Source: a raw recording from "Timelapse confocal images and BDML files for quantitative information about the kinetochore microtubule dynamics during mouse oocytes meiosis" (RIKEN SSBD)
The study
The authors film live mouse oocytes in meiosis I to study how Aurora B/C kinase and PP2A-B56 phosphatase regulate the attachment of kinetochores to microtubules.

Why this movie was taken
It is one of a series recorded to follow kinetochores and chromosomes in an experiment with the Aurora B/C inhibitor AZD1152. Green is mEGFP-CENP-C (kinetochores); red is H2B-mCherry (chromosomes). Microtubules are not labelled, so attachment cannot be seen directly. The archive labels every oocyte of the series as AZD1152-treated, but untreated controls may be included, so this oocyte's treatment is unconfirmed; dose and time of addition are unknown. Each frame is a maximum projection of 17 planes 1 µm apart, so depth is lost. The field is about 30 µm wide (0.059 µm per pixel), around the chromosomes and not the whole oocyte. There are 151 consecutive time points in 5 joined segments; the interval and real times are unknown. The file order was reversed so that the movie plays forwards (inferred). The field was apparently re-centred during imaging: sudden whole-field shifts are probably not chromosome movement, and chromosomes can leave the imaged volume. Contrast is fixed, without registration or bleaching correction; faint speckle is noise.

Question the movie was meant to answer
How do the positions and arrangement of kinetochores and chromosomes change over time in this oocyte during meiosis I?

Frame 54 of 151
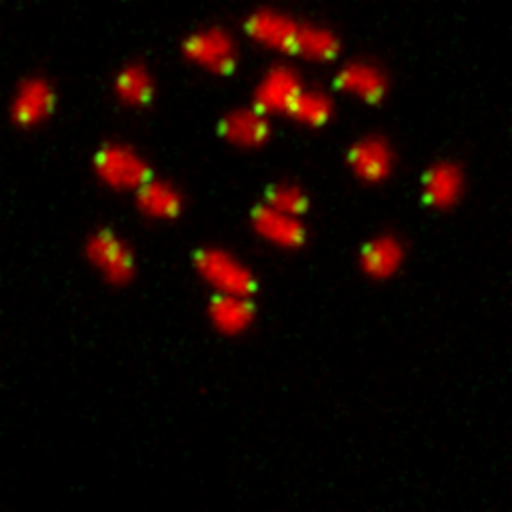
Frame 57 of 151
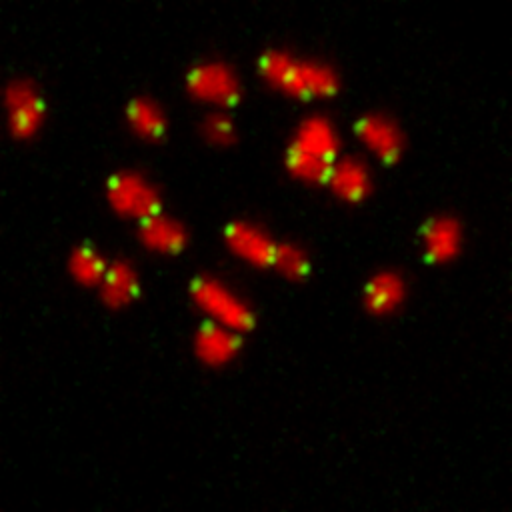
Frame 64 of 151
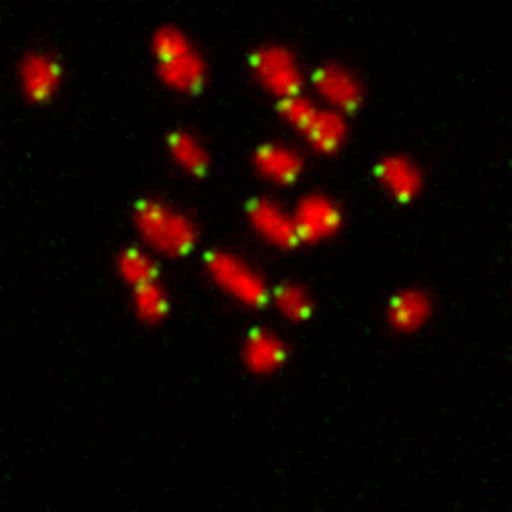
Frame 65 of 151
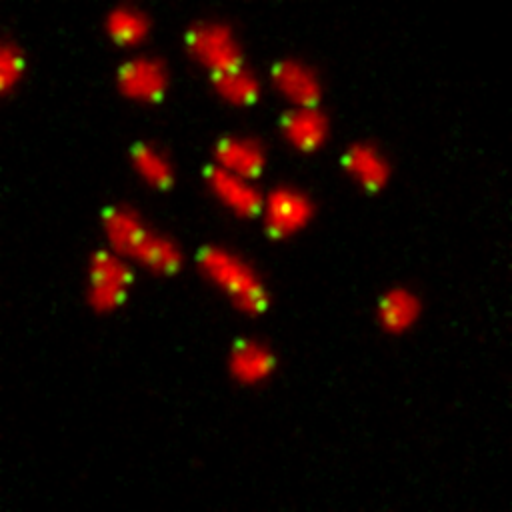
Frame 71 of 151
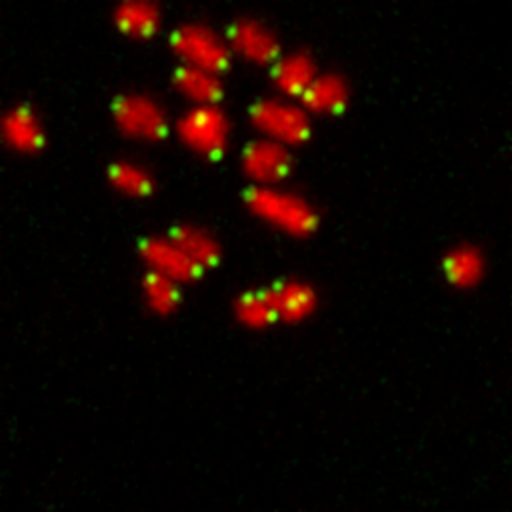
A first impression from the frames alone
Orientation without congression: most bivalents hold opposed kinetochores on a shared axis yet shuttle for more than 50 frames and never settle in a plate. Seen: most CENP-C pairs lie at opposite ends along near-parallel axes. Bivalents still move up to about 8 µm along that axis, pass one another, and keep spacings of about 2 to 4 µm. Known: in mouse meiosis I, orientation and plate formation normally converge, and three other oocytes of this series each gathered a compact plate. Inference: the force that aligns homologues and the force that positions them can be separated. Weak polar ejection force, side-on sliding or an unstable spindle length are all candidates.

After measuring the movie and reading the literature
Chromosomes line up in direction, never in place
In one of four mouse egg cells filmed, most paired chromosomes pointed the same way for about 70 frames but stayed scattered and were then pulled apart without a clear central plate, which resembles the known effect of blocking Aurora B/C kinase, although this cell's treatment is unconfirmed.

The limits come first. Whether this oocyte received AZD1152, how its kinetochores were attached and where they lay in depth cannot be tested here, and the unusual state occurs in 1 of 4 oocytes.

In mouse meiosis I, bivalents normally turn so that homologous kinetochores face opposite poles, stretch, and gather at the equator. The three other oocytes gather: axial SD falls below 3 um 15 frames after sustained order in L4 and 29 in L3; a stricter IQR test gives 24 and 47 frames. In 0716_L4 automatic timing failed and the IQR test was never passed, but binned SD falls to about 2.5 um by frames 121-130.

This oocyte differs. From about frame 44 its bivalents share an axis (order 0.74-0.87 in frames 51-120; 84% of pairs within 20 degrees), yet axial SD stays near 6 um and IQR at 7-9 um until homologues part at about frame 118: some 70 frames of orientation without a plate. Re-centring cancels in relative measures, no frames are duplicated, and projection cannot spread a compact plate across the field, though it can understate stretch and mis-pair spots.

Three points count against the first reading. Shuttling is ordinary: motion over 1-5 frames matches plate-stage bivalents, and L3 just before its plate runs as far over 10-15 frames, so the reader's refutation test is partly met. Stretch is low (2.1-2.4 um against 2.9-3.5 um at maximum in the others), but L3 reads 2.45-2.53 um when it first orients, so only the failure to go on stretching is distinctive. Pairs at the far ends are mostly off-axis (68% beyond 11 um, 1-6% within 8 um).

The end of the movie suggests the cause. Bivalents are pulled apart while scattered, about 110 frames after nuclear collapse against 141 and 160 in L3 and L4 (shared interval assumed), and the two masses become one while summed red does not halve as it tends to in the others. Misalignment, segregation despite it and failed cytokinesis are the published result of Aurora B/C loss or AZD1152 in mouse oocytes. I infer a treated oocyte among three control-like ones (about 0.7), against the archive label that all four were treated.

That separate forces orient and position homologues is only geometrically suggested. The nearest opened paper, PMC3937256, reports the misalignment, live oscillation and cytokinesis failure; Sgol2 loss and reduced KIF11 also uncouple these steps. What is left as new is the shared orientation of a scattered set, measured in one oocyte. The probable source paper could not be read.

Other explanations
(a) Separate forces for orientation and position (weak polar ejection force, side-on sliding): possible proximate mechanism within the main explanation, about 0.3. For: low stretch. Against: axial mobility is ordinary; weak tension suffices. Untested, no microtubules. (b) Impaired spindle elongation, as with low KIF11: about 0.1. For: low stretch. Against: long axial spread and no anaphase delay; PMC12457643 reports delayed or blocked anaphase. (c) Spontaneously abnormal oocyte or phototoxicity, including the case that all four were treated as labelled: about 0.2. For: 1 of 4, treatment unconfirmed. Against: the combination of misalignment, separation and re-merging. (d) Projection, rotation or re-centring artefact as the cause of the scatter: below 0.05. Projection can hide or shrink spread but cannot scatter a compact plate across 20 um in the image; the same pipeline registers narrowing in the three others. Projection could, however, understate stretch and merge or mis-pair spots, and could make two masses look like one. (e) Reversed or misordered file: below 0.05; all four movies run from dispersed chromatin to homologue separation.

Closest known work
NEAREST, opened: PMC3937256 (passages), Balboula and Schindler 2014. Same: dominant-negative AURKC (blocks B and C) and high-dose ZM447439/AZD1152 give misaligned chromosomes, homologue separation (univalents) and cytokinesis failure with polar body retraction; AURKC-L93A oocytes imaged live have chromosomes oscillating between nearly aligned and misaligned throughout, with misaligned ones beside the poles and uncorrected attachments. Differs, and what is left as new: in the passages read, no kinetochore-axis measurement and no report of shared orientation across a scattered set. PMC4534787 (opened): review; misalignment, abnormal attachment, premature segregation and cytokinesis failure, partly recapitulated by ZM447439 and AZD1152. PMC12457643 (opened): Kif11 haploinsufficiency; misalignment, stretching only in the inner spindle, delayed or blocked anaphase. PMC3816256 (opened): Sgol2 loss uncouples congression from stretching, but with excess stretching, the opposite of this oocyte. PMC5733479 (opened): review. PMC10329006 (abstract only): in C. elegans oocytes congression, orientation and alignment are treated as separate phases; holocentric, different organism. PMC3187553 could not be opened.

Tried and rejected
Enhanced shuttling as the special feature: rejected (swap rate lower here, a check, though tight plates make swaps and identity errors easier). Displacement in the disordered early windows of the others (axial RMS up to 3.7 um at lag 10) is larger than here but not usable, because the axis is ill-defined and pair identity poor. Lower axis order in the others' plates (about 0.5-0.7) is not taken as biology, since dense plates cause mis-pairing. Automatic order onset failed for 0716_L4; the IQR plate test failed for 0716_L4 and came late for L3. Axial SD driven only by outlier bivalents: rejected, IQR is also 7-9 um. Duplicate frames: none. Not testable: 3D motion, attachment, treatment, cytokinesis.

